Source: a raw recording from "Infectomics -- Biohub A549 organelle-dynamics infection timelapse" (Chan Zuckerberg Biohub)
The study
Live human lung adenocarcinoma A549 cells carrying a fluorescent organelle reporter and a viral-infection sensor are filmed on Mantis, a label-free and light-sheet fluorescence microscope, uninfected or with Zika or dengue virus.

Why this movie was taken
It is one of 12 dengue fields (MOI 5, wells C2 and C4) with the G3BP1 marker, here well C4; uninfected and Zika fields were also filmed. It was not chosen for any event and may be uneventful. Top panel, fluorescence: green, G3BP1 (cytosolic; gathers in stress granules); magenta, mCherry infection sensor. From general knowledge, not the record, such sensors are anchored in the endoplasmic reticulum and move into the nucleus once cut by the viral protease. Bottom panel: phase of the same field, one plane. 22 frames, 27.8 min apart, 5 to 14.73 h after infection (taking the archive's time as the first frame); 0.190 µm per pixel. Fluorescence is a projection that may miss part of the cells' depth, shown with gamma 0.7; the brightest parts can saturate. Bleaching, drift and focus are uncorrected. Fields of one well may overlap.

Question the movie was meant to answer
Do the distribution of G3BP1, the location of the sensor and the cells' appearance change during these hours after dengue virus is added, and if so when and in which cells?

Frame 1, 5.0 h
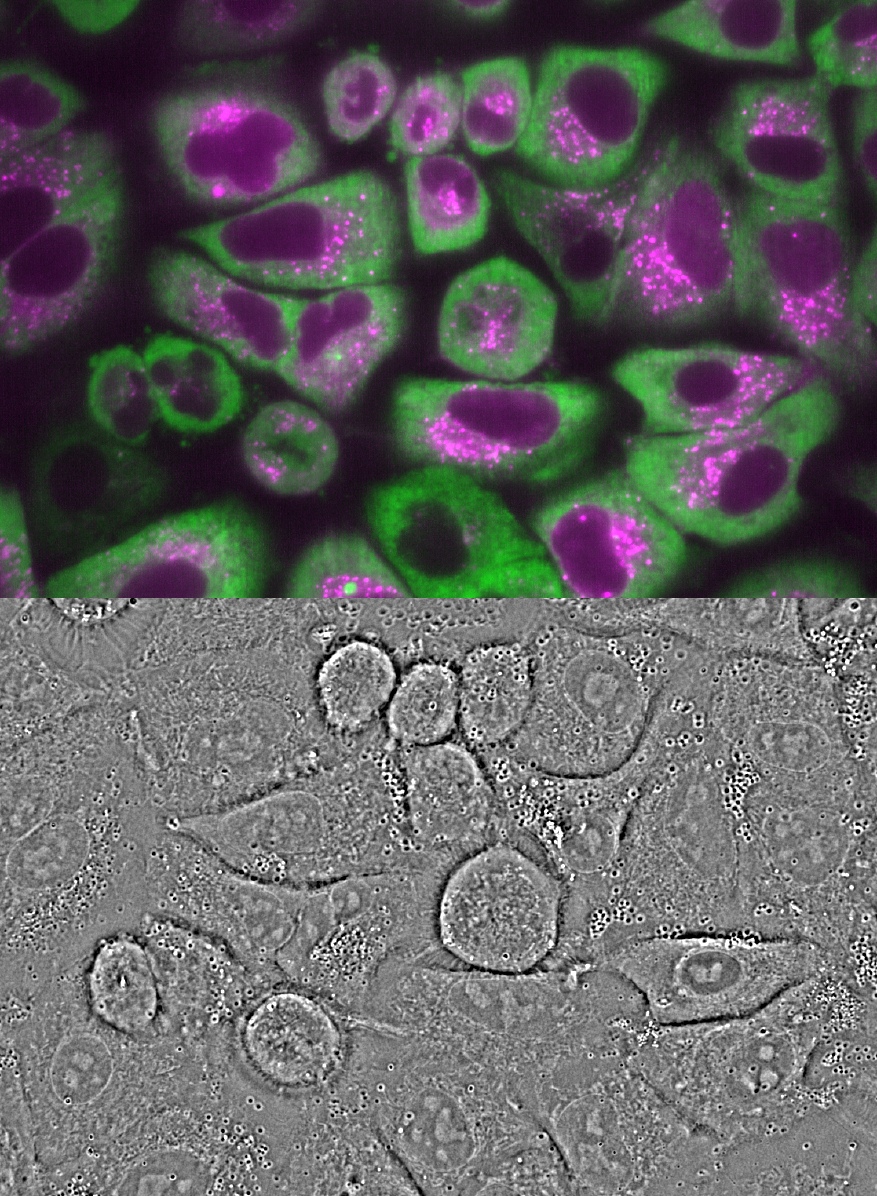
These A549 lung epithelial cells carry two reporters of a contest between virus and host. Dengue's RNA is translated at the endoplasmic reticulum, where the viral protease NS2B-3 matures viral proteins; a sensor of this type would be cut there and release mCherry to the nucleus. G3BP1 is an RNA-binding protein that normally disperses through the cytosol and condenses with stalled mRNAs into stress granules when translation initiation is blocked. The movie asks whether either changes, and in which cells.

At 5 h the cells look largely unstressed: G3BP1 fills the cytosol smoothly and is kept out of nuclei, with only an isolated bright spot in a cell with a lobed nucleus and another in a cell at the lower edge. Yet mCherry already fills most interphase nuclei. So early in infection, this is probably baseline leakage or cleavage, so nuclear signal alone cannot mark infection; a rise within a cell would say more. The mCherry puncta beside nuclei are perhaps lysosomes, where mCherry survives degradation. One G3BP1-rich cell has little sensor and would report poorly.

The population is probably still dividing: one rounded cell has a central bar that excludes G3BP1, consistent with a metaphase plate, and small paired cells resemble new daughters.

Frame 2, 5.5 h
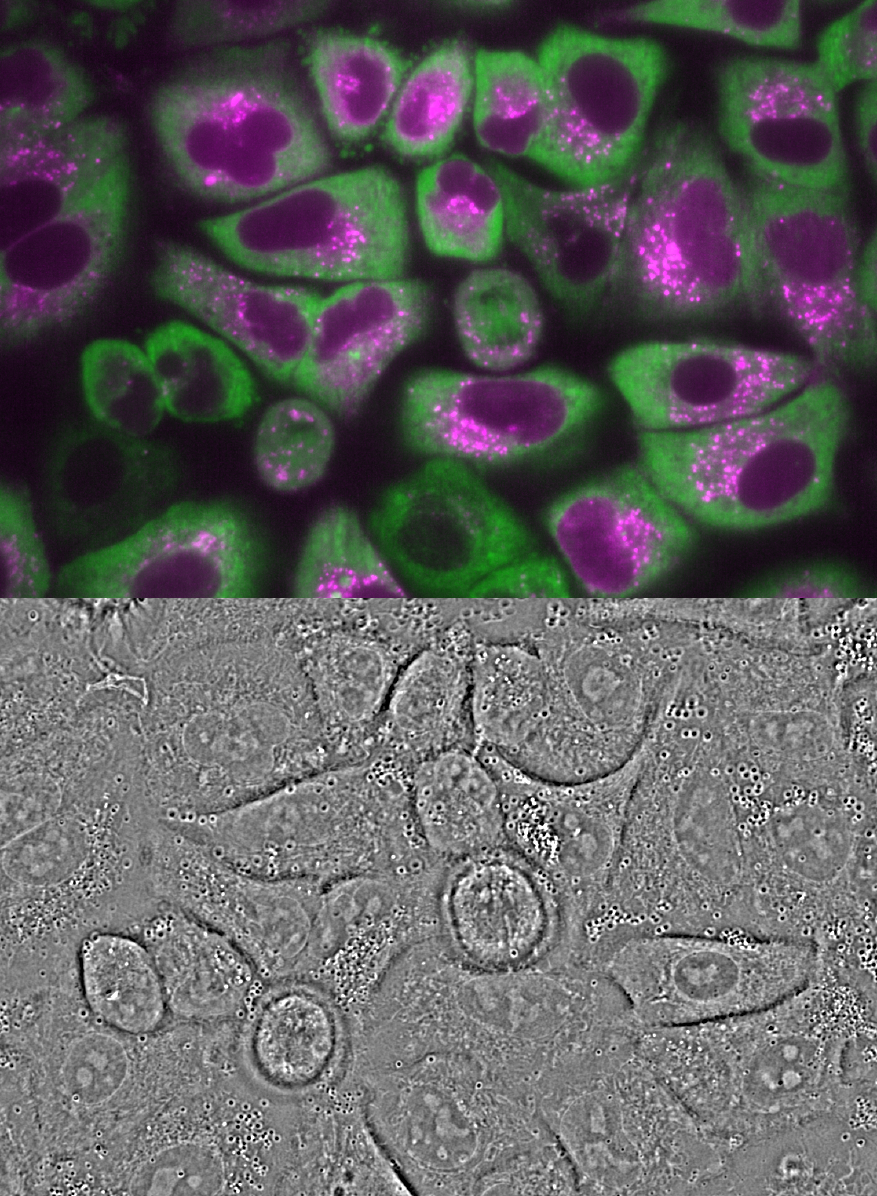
Cell division, rather than a clear antiviral response, accounts for the largest changes. The polygonal cell in the middle of the field, which had no sharply bounded nucleus at 5.0 h, contracts into a smaller sphere. Its mCherry puncta, gathered centrally before, now lie around the periphery, while G3BP1 occupies the middle between two darker zones that are probably separating chromosome sets. This fits nuclear envelope breakdown followed by anaphase, with cytosolic protein filling the former nuclear space while the spindle displaces organelles. The rounded cell with the suspected metaphase plate remains round, but its bar is no longer distinct and no separation is visible.

The neighbouring small cells at the top are spreading, and their nuclei become smoother and more evenly filled with mCherry, as expected if they are daughters rebuilding nuclei after mitosis. A nuclear mCherry rise within one cell can therefore also follow division, so it need not mean viral cleavage.

Elsewhere G3BP1 stays diffuse. The focus in the lobed-nucleus cell persists and the one at the lower edge is less distinct, giving no sign of widespread granule assembly.

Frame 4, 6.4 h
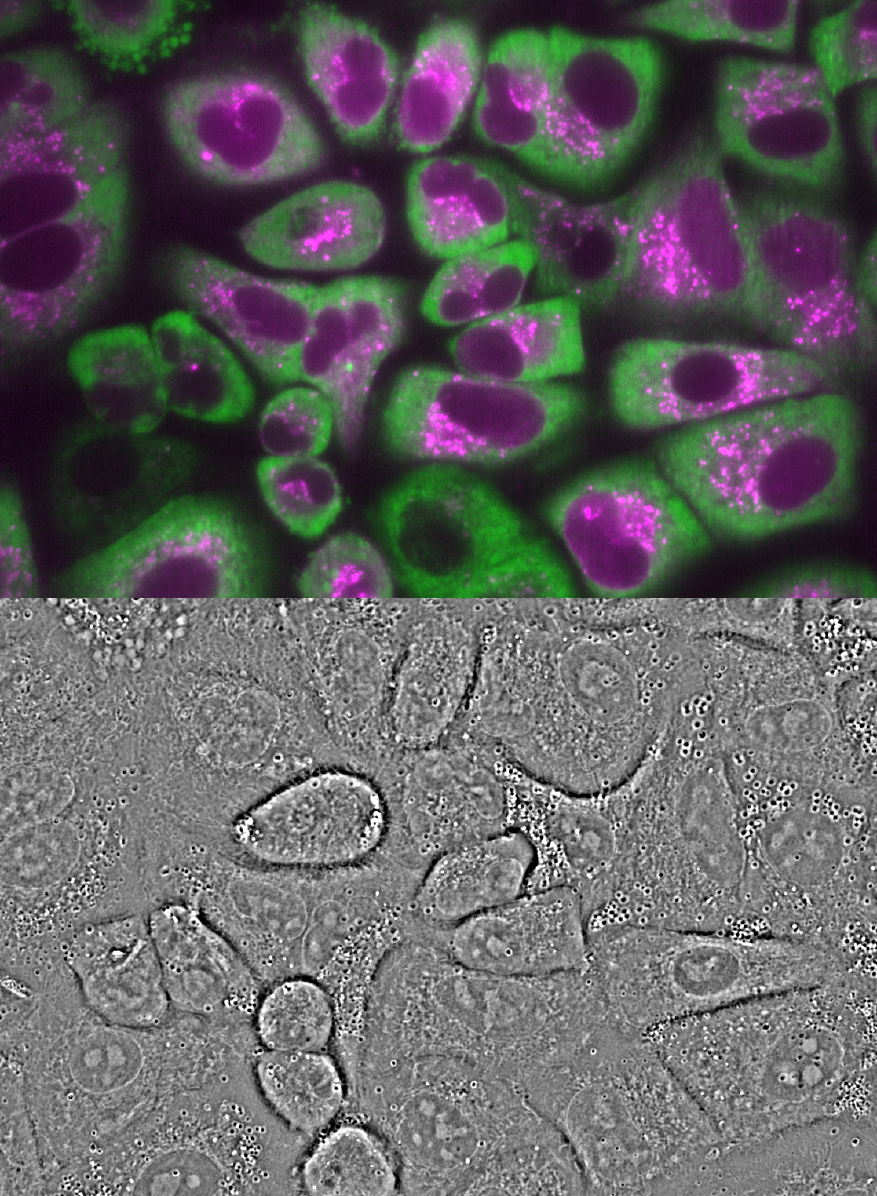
Mitosis still drives most of the change. Both rounded cells have completed division: each was replaced by two daughters at 5.9 h, confirming that they were mitotic. The daughters of the central cell are already flattening, while the other pair stays rounder. In all four, nuclei have re-formed, exclude G3BP1 and contain mCherry, which probably re-enters by import or diffusion, or was trapped as envelopes closed. That strengthens the warning that nuclear sensor can return without new cleavage.

The pointed, spread cell to their upper left retracts only after 5.9 h. Its sharply bounded mCherry nucleus is lost and its puncta gather centrally, suggesting mitotic entry with envelope breakdown. A lower-edge cell has also rounded. At the upper-left edge, a G3BP1-filled cell that was round and tethered by fine fibres at 5.0 h, probably retraction fibres, now re-expands while blebbing strongly. That order fits respreading after mitosis better than death, although the field edge hides any division.

A small G3BP1 focus persists in the tapered, lobed-nucleus cell. G3BP1 stays diffuse elsewhere, so there is no widespread stress-granule response.

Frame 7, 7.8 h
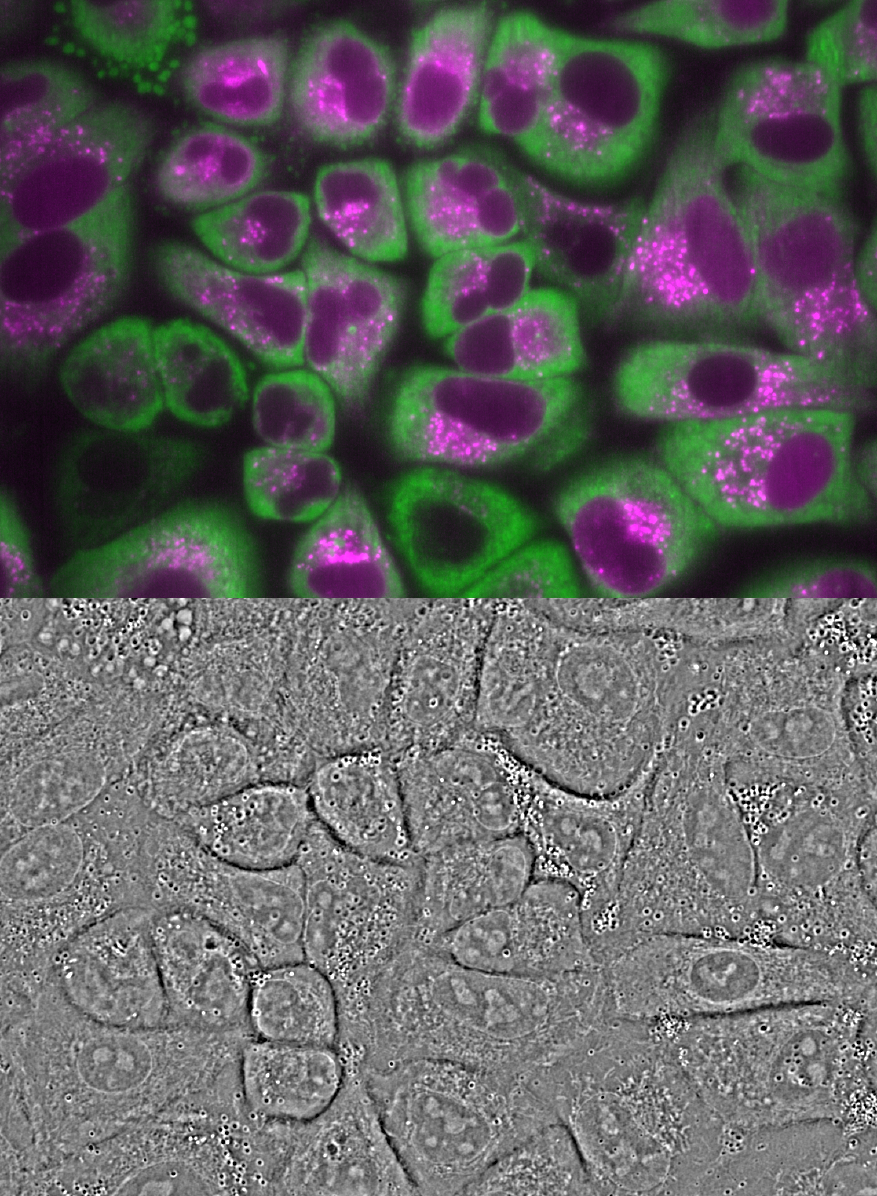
Division continues to dominate. The pointed cell did enter mitosis: it pinches into two blebbing halves at 6.9 h, and by 7.3 h both daughters have mCherry-filled nuclei that exclude G3BP1. The spread cell above it still has a nucleus at 6.9 h, rounds with G3BP1 in its centre and mCherry puncta around the edge at 7.3 h, and has become two nucleated daughters by 7.8 h. Rounding, chromosome segregation and nuclear rebuilding therefore take less than an hour, so any viral effect has not blocked mitosis in these cells.

The upper-left cell keeps its G3BP1 and stays spread beneath a fringe of blebs, which argues against membrane rupture. In the left-hand daughter pair, G3BP1 is uneven and rim-like around smooth dark lobes already present at 5 h, more likely lobed nuclei than a sign of stress granules.

The lone focus in the lobed-nucleus cell has dimmed, and no widespread granules form. A first sensor change may be starting: in the large, non-dividing lower-right cell, nuclear mCherry is nearly twice its 5 h level by 7.8 h, while most established nuclei are flat. Division cannot explain this rise; early protease cleavage could.

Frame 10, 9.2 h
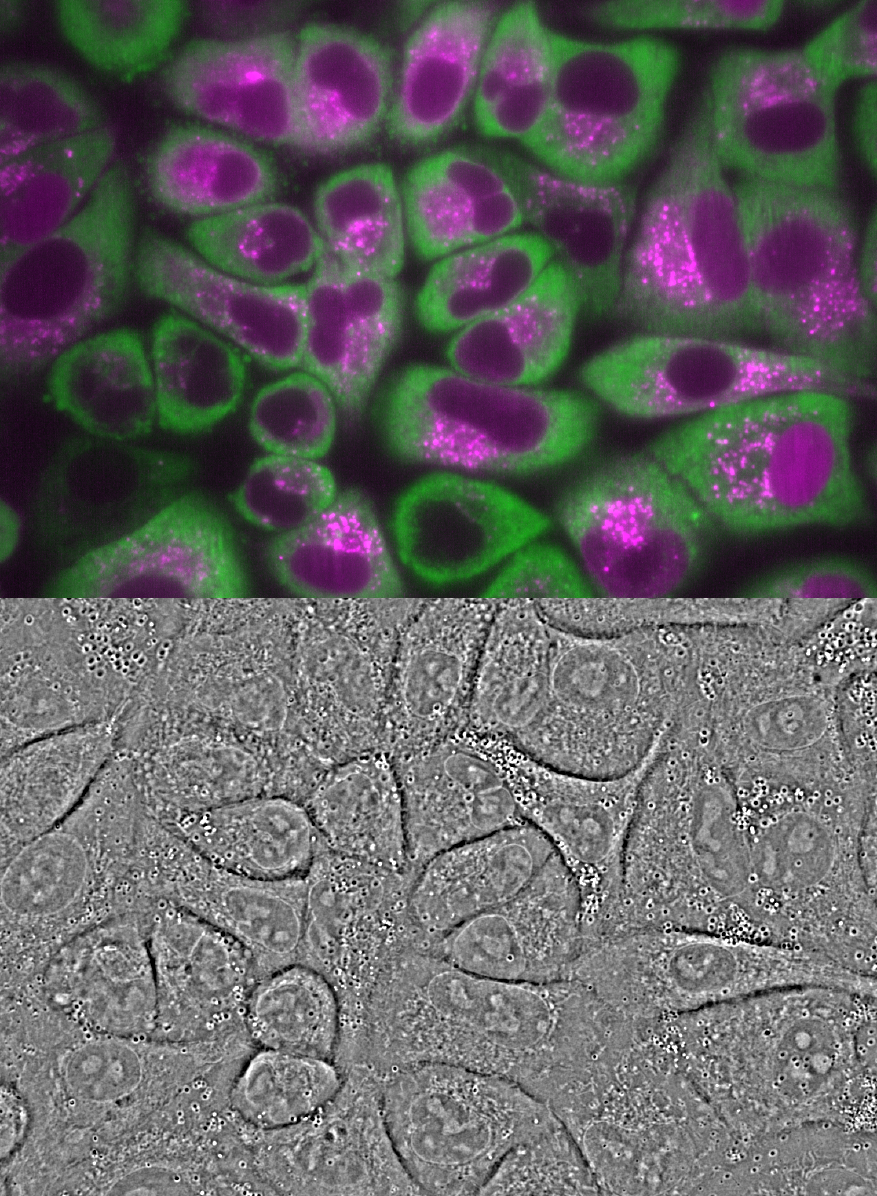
A few established cells begin to separate from the rest by their sensor. In the large lower-right cell, which has not divided, nuclear mCherry climbs through the interval to about three times its 5 h level. The cell at the top edge and a spread cell at the left edge also rise, to about twofold and threefold, while many neighbouring nuclei stay flat. That cell-by-cell timing fits protease activity starting asynchronously; in another dengue sensor line, nuclear translocation began about 8 h after infection [PMC9640912].

No division is completed in this interval, and most recent daughters are rebuilding their interphase shape. The central pair spreads and presses together. The lower pair stays small and rounded about three hours after dividing, so adhesion probably recovers at different speeds. The left-edge cell with the rising sensor has narrowed, perhaps retracting before mitosis.

The blebbing upper-left cell stays fringed through 8.7 h, then is smooth-edged at 9.2 h while keeping its G3BP1. Phase loses the blebs too, so this is probably reversible cortical blebbing rather than an effect of fluorescence focus.

G3BP1 stays mostly diffuse, so sensor cleavage, if that is what this is, precedes any clear granule response.

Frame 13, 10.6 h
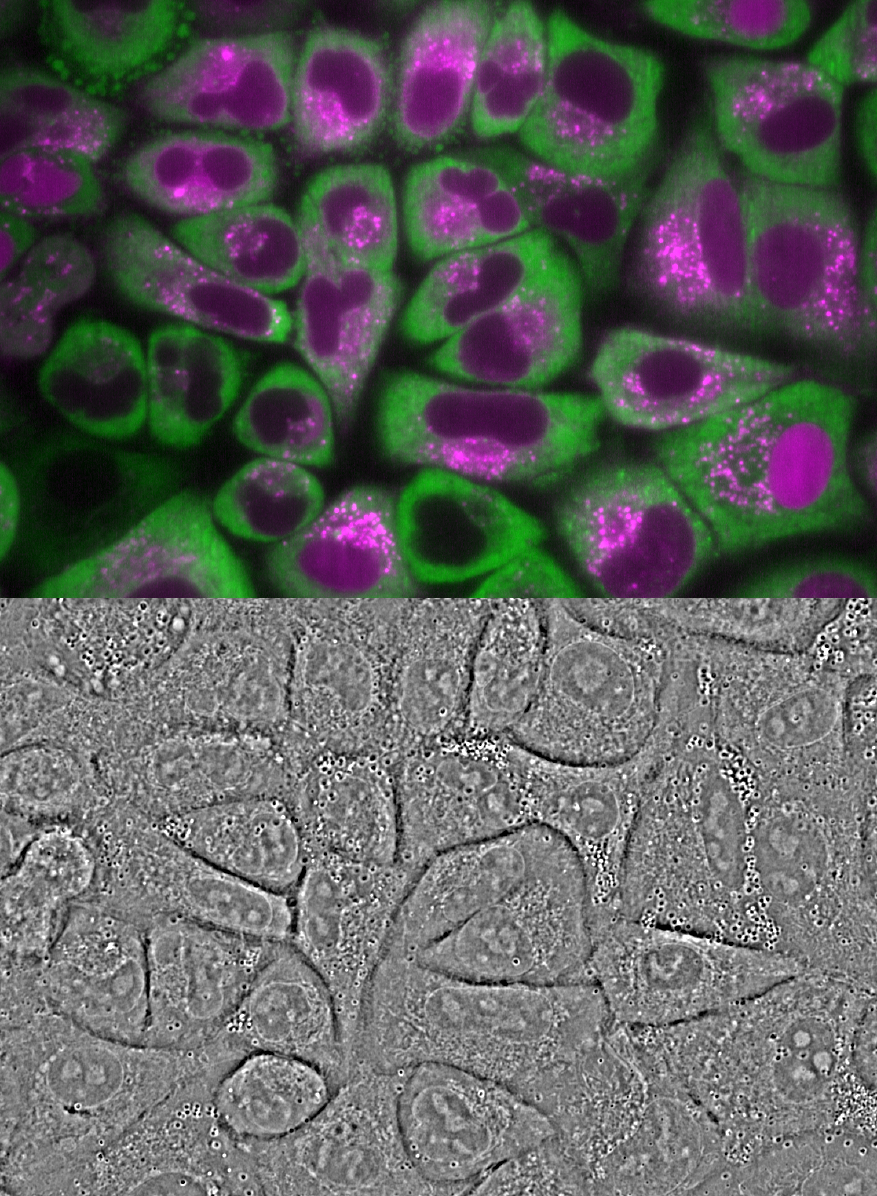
Division resumes at the left edge while the sensor keeps rising elsewhere. The narrowed left-edge cell was indeed retracting: by 9.6 h it is a sphere with central mCherry puncta, and by 10.1 h nuclear mCherry has returned in a daughter, with a probable sister at the field edge by 10.6 h. The parent's nucleus was already enriched in mCherry, so the daughter has probably inherited at least part of this signal. The large cell below keeps its nucleus at 9.6 h and loses its sharp boundary by 10.1 h; at 10.6 h it is a pinched, two-lobed body, probably in cytokinesis. Its own nucleus had stayed dim.

In cells that do not divide, the contrast grows: nuclear mCherry in the lower-right cell is about four times its 5 h level by 10.6 h and in the top-edge cell about three times, and a lower-edge cell begins to follow. Most neighbours change little. Protease cleavage would explain this better than nuclear rebuilding.

The upper-left cell is again ringed with G3BP1-filled blebs from 9.6 h, so its smooth phase was not lasting. The older left-hand pair blebs too, then smooths.

G3BP1 shows no sustained granules, even in the sensor-rich cells.

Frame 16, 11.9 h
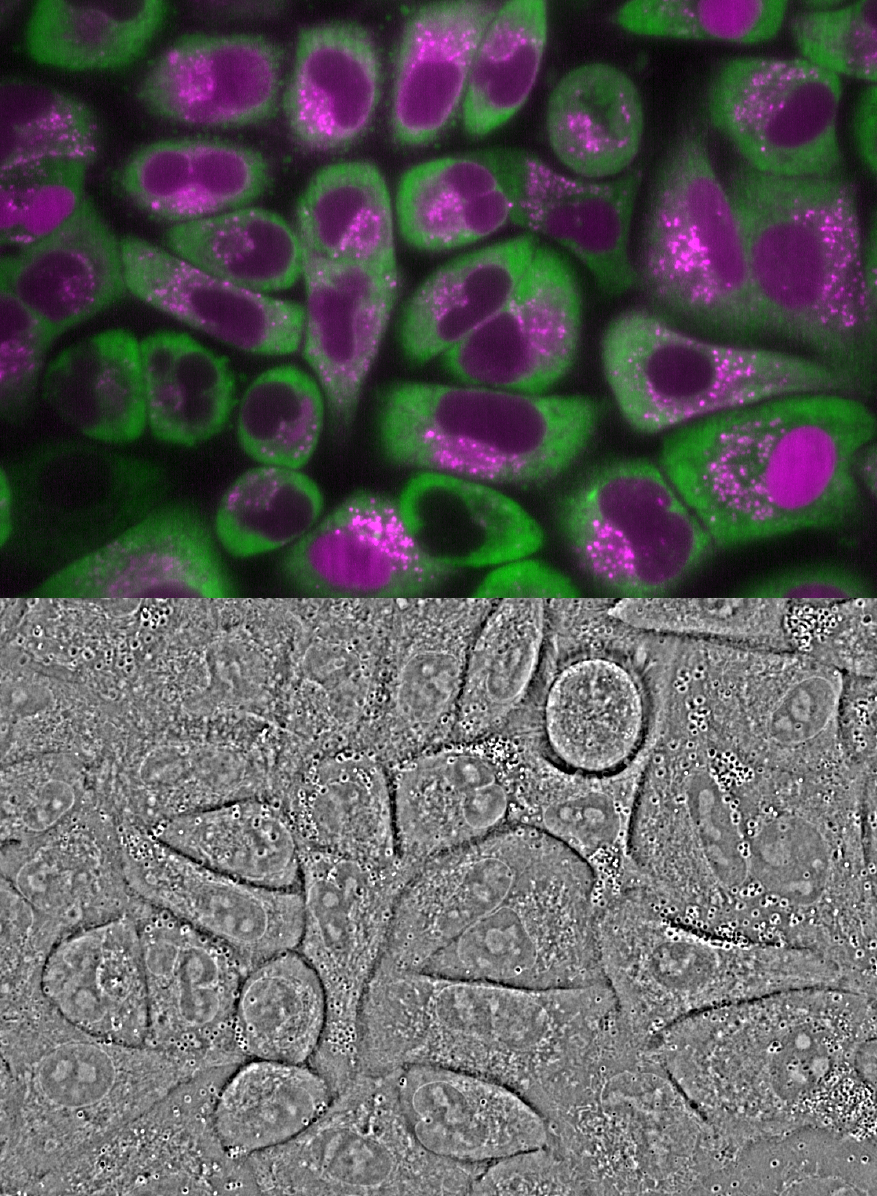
The cells still commit to mitosis and finish it nearly 12 h after dengue was added, so infection has not imposed a general cell-cycle arrest. The pinched cell at the left edge was indeed in cytokinesis: by 11.0 h a spread daughter has a re-formed nucleus, with a probable sister at the edge. The large G3BP1-rich cell near the top keeps its nucleus through 11.5 h, although it has begun to narrow; by 11.9 h it is a sphere with G3BP1 mixed through its interior and no clear nuclear outline, consistent with envelope breakdown.

The upper-left cell blebs until 11.0 h, then turns smooth and looks flatter by 11.9 h, favouring reversible cortical blebbing over death. The older left-hand pair blebs again and smooths, so its cortex also remains unstable.

Sensor-rich cells now stand out. The lower-right and top-edge nuclei hold about four times their 5 h mCherry, a lower-edge nucleus is more than half again as bright as at 7.8 h, and the upper-left-edge daughter is rich too; other established nuclei remain near their starting level. This fits protease activity in a subset of cells. G3BP1 stays diffuse in these cells; small foci lie in a lower-edge cell without a sensor rise, so they do not track it.

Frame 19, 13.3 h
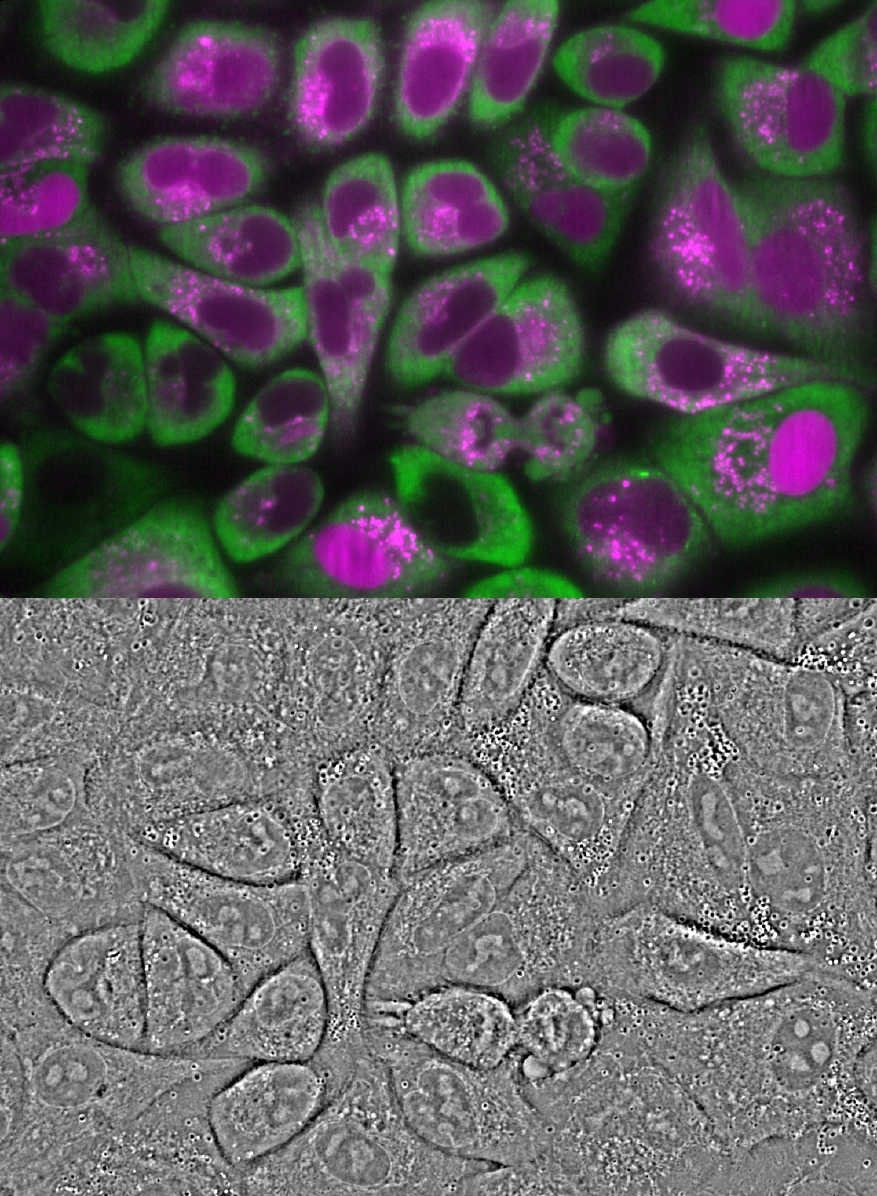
The cells keep dividing, and one central cell passes from an intact nucleus to cytokinesis in under an hour. This elongated cell, below the paired daughters, still has an mCherry-filled nucleus at 12.4 h. By 12.9 h G3BP1 has entered the former nuclear space and the puncta lie in two groups flanking a faint band, probably the chromosomes. It barely rounds first, yet by 13.3 h it is pinched into two blebbing halves, trailing thin processes that are probably retraction fibres. The sphere near the top was also mitotic: it has split by 12.4 h, and both daughters have clear nuclei by 12.9 h.

The sensor change spreads to more cells. The lower-edge nucleus brightens by half between 12.4 and 13.3 h, the lower-right one keeps climbing to about six times its 5 h level, and the upper-right cell, dim for most of the movie, reaches about three times its start. The spindle-shaped cell beside them barely changes. This fits protease activity beginning later in some cells.

One lower-edge cell with little sensor change keeps a small G3BP1 focus while its lobed nucleus becomes rounder; the sensor-rich cells keep G3BP1 diffuse. The upper-left cell blebs again, then smooths, supporting reversible cortical activity.

